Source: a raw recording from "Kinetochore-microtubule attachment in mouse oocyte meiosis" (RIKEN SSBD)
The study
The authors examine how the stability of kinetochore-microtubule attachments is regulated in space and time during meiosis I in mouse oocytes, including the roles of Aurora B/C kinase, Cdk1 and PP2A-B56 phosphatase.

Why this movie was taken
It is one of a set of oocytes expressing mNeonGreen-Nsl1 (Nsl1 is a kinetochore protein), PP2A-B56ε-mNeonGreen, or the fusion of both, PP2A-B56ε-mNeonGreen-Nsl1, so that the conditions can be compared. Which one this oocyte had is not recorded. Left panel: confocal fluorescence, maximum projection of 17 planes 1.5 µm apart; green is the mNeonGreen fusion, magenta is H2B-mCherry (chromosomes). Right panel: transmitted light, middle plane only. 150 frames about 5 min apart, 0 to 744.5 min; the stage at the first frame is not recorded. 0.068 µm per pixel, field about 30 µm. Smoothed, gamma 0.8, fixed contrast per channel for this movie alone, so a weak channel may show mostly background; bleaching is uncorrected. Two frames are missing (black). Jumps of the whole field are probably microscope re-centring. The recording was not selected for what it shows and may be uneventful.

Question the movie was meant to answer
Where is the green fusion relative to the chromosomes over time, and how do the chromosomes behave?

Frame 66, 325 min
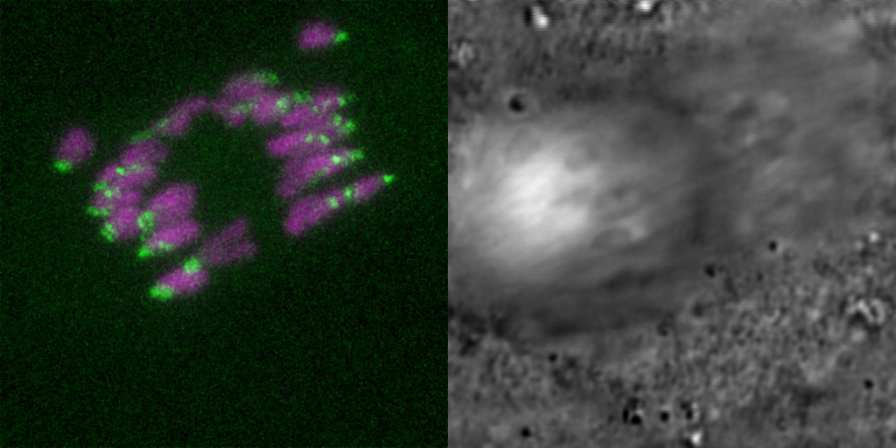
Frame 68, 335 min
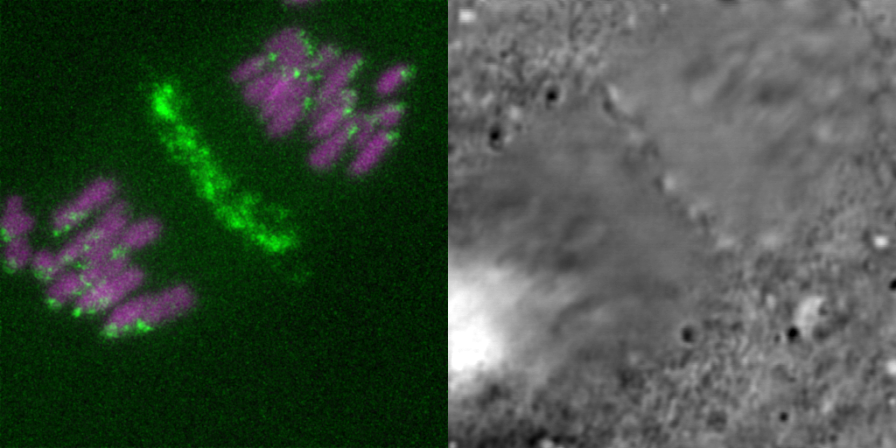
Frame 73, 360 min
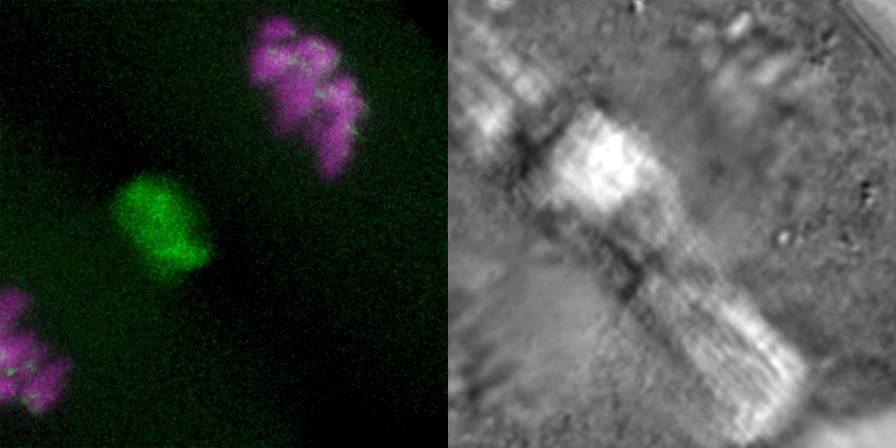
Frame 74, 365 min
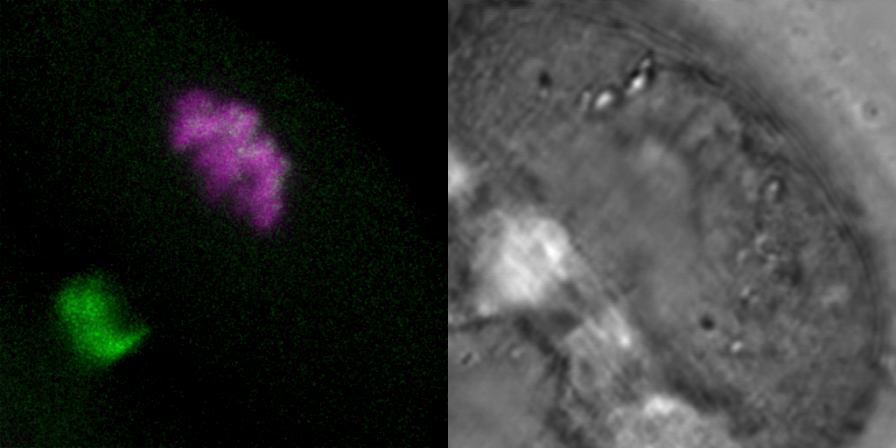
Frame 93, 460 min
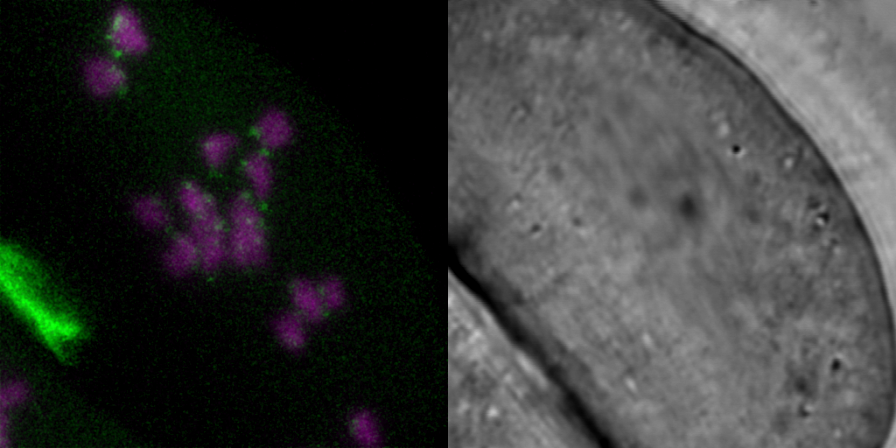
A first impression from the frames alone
The midzone keeps a large plate of fusion that brightens again in meiosis II and then disappears within about one frame. Seen: the fusion leaves kinetochores as a band about 14 µm long forms by 335 min. The band compacts by 360 min, but instead of becoming a tiny midbody it persists as a hook-shaped and then plate-like body, is large and bright at 400-425 min as kinetochores reload, thins along the boundary by 445-465 min, and is gone in the next frame (notes: 465-470 min, with its site still in view). Known: Nsl1 alone is not expected at the midzone; B56 is reported at the central spindle. Inference: a persisting midzone remnant could be a fusion reservoir that binds more protein as Cdk1 activity returns and is then released by a switch, abscission or collapse of its microtubules. Compaction, regrowth and sudden loss in sequence are not explained by simple midbody maturation.

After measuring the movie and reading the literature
Egg-division midbody glows two hours, then vanishes
After a mouse egg cell's first division, a disc of green fusion protein stays at the junction of the two cells for about two hours and is then lost from view, but its apparent re-brightening largely accompanies frame-wide changes in green signal, and whether the loss is real or the disc left the imaged depth cannot be told.

What cannot be settled comes first. Each frame is a maximum projection of 17 planes, smoothed and contrast-scaled. Depth, tilt and display could therefore produce both the second brightening and the sudden loss, and the single planes needed to test this are not available. The construct in each oocyte is not recorded.

What is seen: as the homologous chromosomes part, the green fusion forms dots and then a band about 16 µm long across the spindle middle, while kinetochore dots remain. The band compacts to about 6 x 5 µm and then persists as a plate about 9 x 4.5 µm while meiosis II chromosomes reload fusion and scatter. A lasting body occurs in 3 of 4 oocytes, as a large plate in 2 of 4 (here and 150227_L15), as a small spot in 1 (150118_L2), and not at all in 1 (150211_L2). The two division products here look unusually similar in size by eye, and a wide bridge may explain the large plate; neither was measured.

The second brightening is one event in one oocyte. Displayed signal rises 2.5-fold from frame 75 to 83, then swings. Totals and frame-to-frame changes accompany cytoplasm green (rho 0.61 and 0.78), but plate mean does so only weakly (rho 0.41, p 0.07), and plate/cytoplasm is not flat: it rises between 73 and 75 and is highest at 90-94. A global change is the more likely reading, not a proved one.

The loss is real in the image and not a lateral exit, since the site stays in the field at frames 95-98. It is not one clean step: the plate thins from frame 89 and its total more than halves over 92-94, while the middle-plane boundary slides about 3 µm across it. In L15 the plate goes between two 15-min frames without fading first, though the transmitted-light view also changes. In L2 the spot dims below threshold and returns before it is lost. Last sightings are 140, 90 and 140 min after anaphase in the main movie, L15 and L2. Depth exit or tilt and true loss are about equally likely.

The core is ordinary. The nearest opened paper, PMC10654508, shows mouse meiotic midbody proteins lasting into metaphase II, with abscission probably late. B56 acts with KIF4A at the central spindle, as cited in PMC7108865. What is left as new is a B56-type fusion on that midbody and, possibly, its abrupt release. A Cdk1-recharged reservoir with a release switch is untested and not supported.

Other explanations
1. Reservoir recharged by returning Cdk1 and released by a switch: about 5%. For: the displayed plate is brightest near kinetochore reloading (n = 1). Against: brightness moves with cytoplasm. No Cdk1 reporter, bleaching or photoconversion, so untested.
2. Depth exit or tilt with no biological loss: about 50% for the final step. Not testable without planes. A weak point: the boundary in the middle plane lies within 0.6-2.4 µm of the plate, which does not suggest a plate far from the middle plane if the boundary is flat.
3. Bleaching: <3%. Kinetochore and cytoplasm green remain after frame 95.
4. Lateral exit: excluded at frames 95-98 in the main movie. In L15 the predicted site (about 163,38) is in the field at 37. In L2 at 126 the two registrations disagree and the polar body leaves the view, so it is not excluded there.
5. Missing or spliced frame: 88 is black; 93-96 are present and distinct.
6. Overexpression aggregate at the bridge: about 10%. Against: ordered midzone dots and band first (frames 67-69).

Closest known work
Nearest: PMC10654508 (opened), mouse oocyte meiotic midbody. MKLP1 and PRC1 persist with a midbody remnant at metaphase II; CHMP4B data suggest abscission only after the metaphase II spindle forms; symmetric division by compression removes the midbody cap. Same: midzone to midbody persisting into meiosis II. Left as new: a B56-type fusion marking it, and, only if real, its abrupt loss.
PMC7108865 (opened at passages): cites Bastos et al. 2014 for KIF4A-PP2A-B56 regulating the anaphase central spindle; human cells. Bastos 2014 itself was not found. PMC7072534 (opened at passages): review of PP2A-B56 in mouse oocyte meiosis I; no midzone or midbody passage returned. PMC6398977 (opened at passages): B56 isoforms at kinetochore and centromere; no midzone passage returned. Abstract only: PMC4074394 (large polar bodies in DMSO-treated mouse oocytes), PMC5268449 (Kif4 in mouse oocytes), PMC10979585 (KIFC3 from centromeres to midbody, mouse oocytes).

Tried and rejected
Lateral exit in the main movie: rejected by registration. Re-brightening as an independent event: not supported, though not excluded. Chromosome sharpness as a depth marker: no jump at 94-95 (0.0081 to 0.0077), a slow fall to about 0.005 by frame 122; does not decide. L2 spot after 125: not found, apart from one weak candidate at 140 (filter score 21 against about 120-160 before). In L2 at 102 and 114 the threshold missed the spot, but a dim one is visible, so these are dimmings and not full disappearances. First measuring script failed on an import, rerun. Not run: tracking the plate's site beyond frame 98; later frames were only sampled by eye and show no plate. Size of the two cells was not measured.

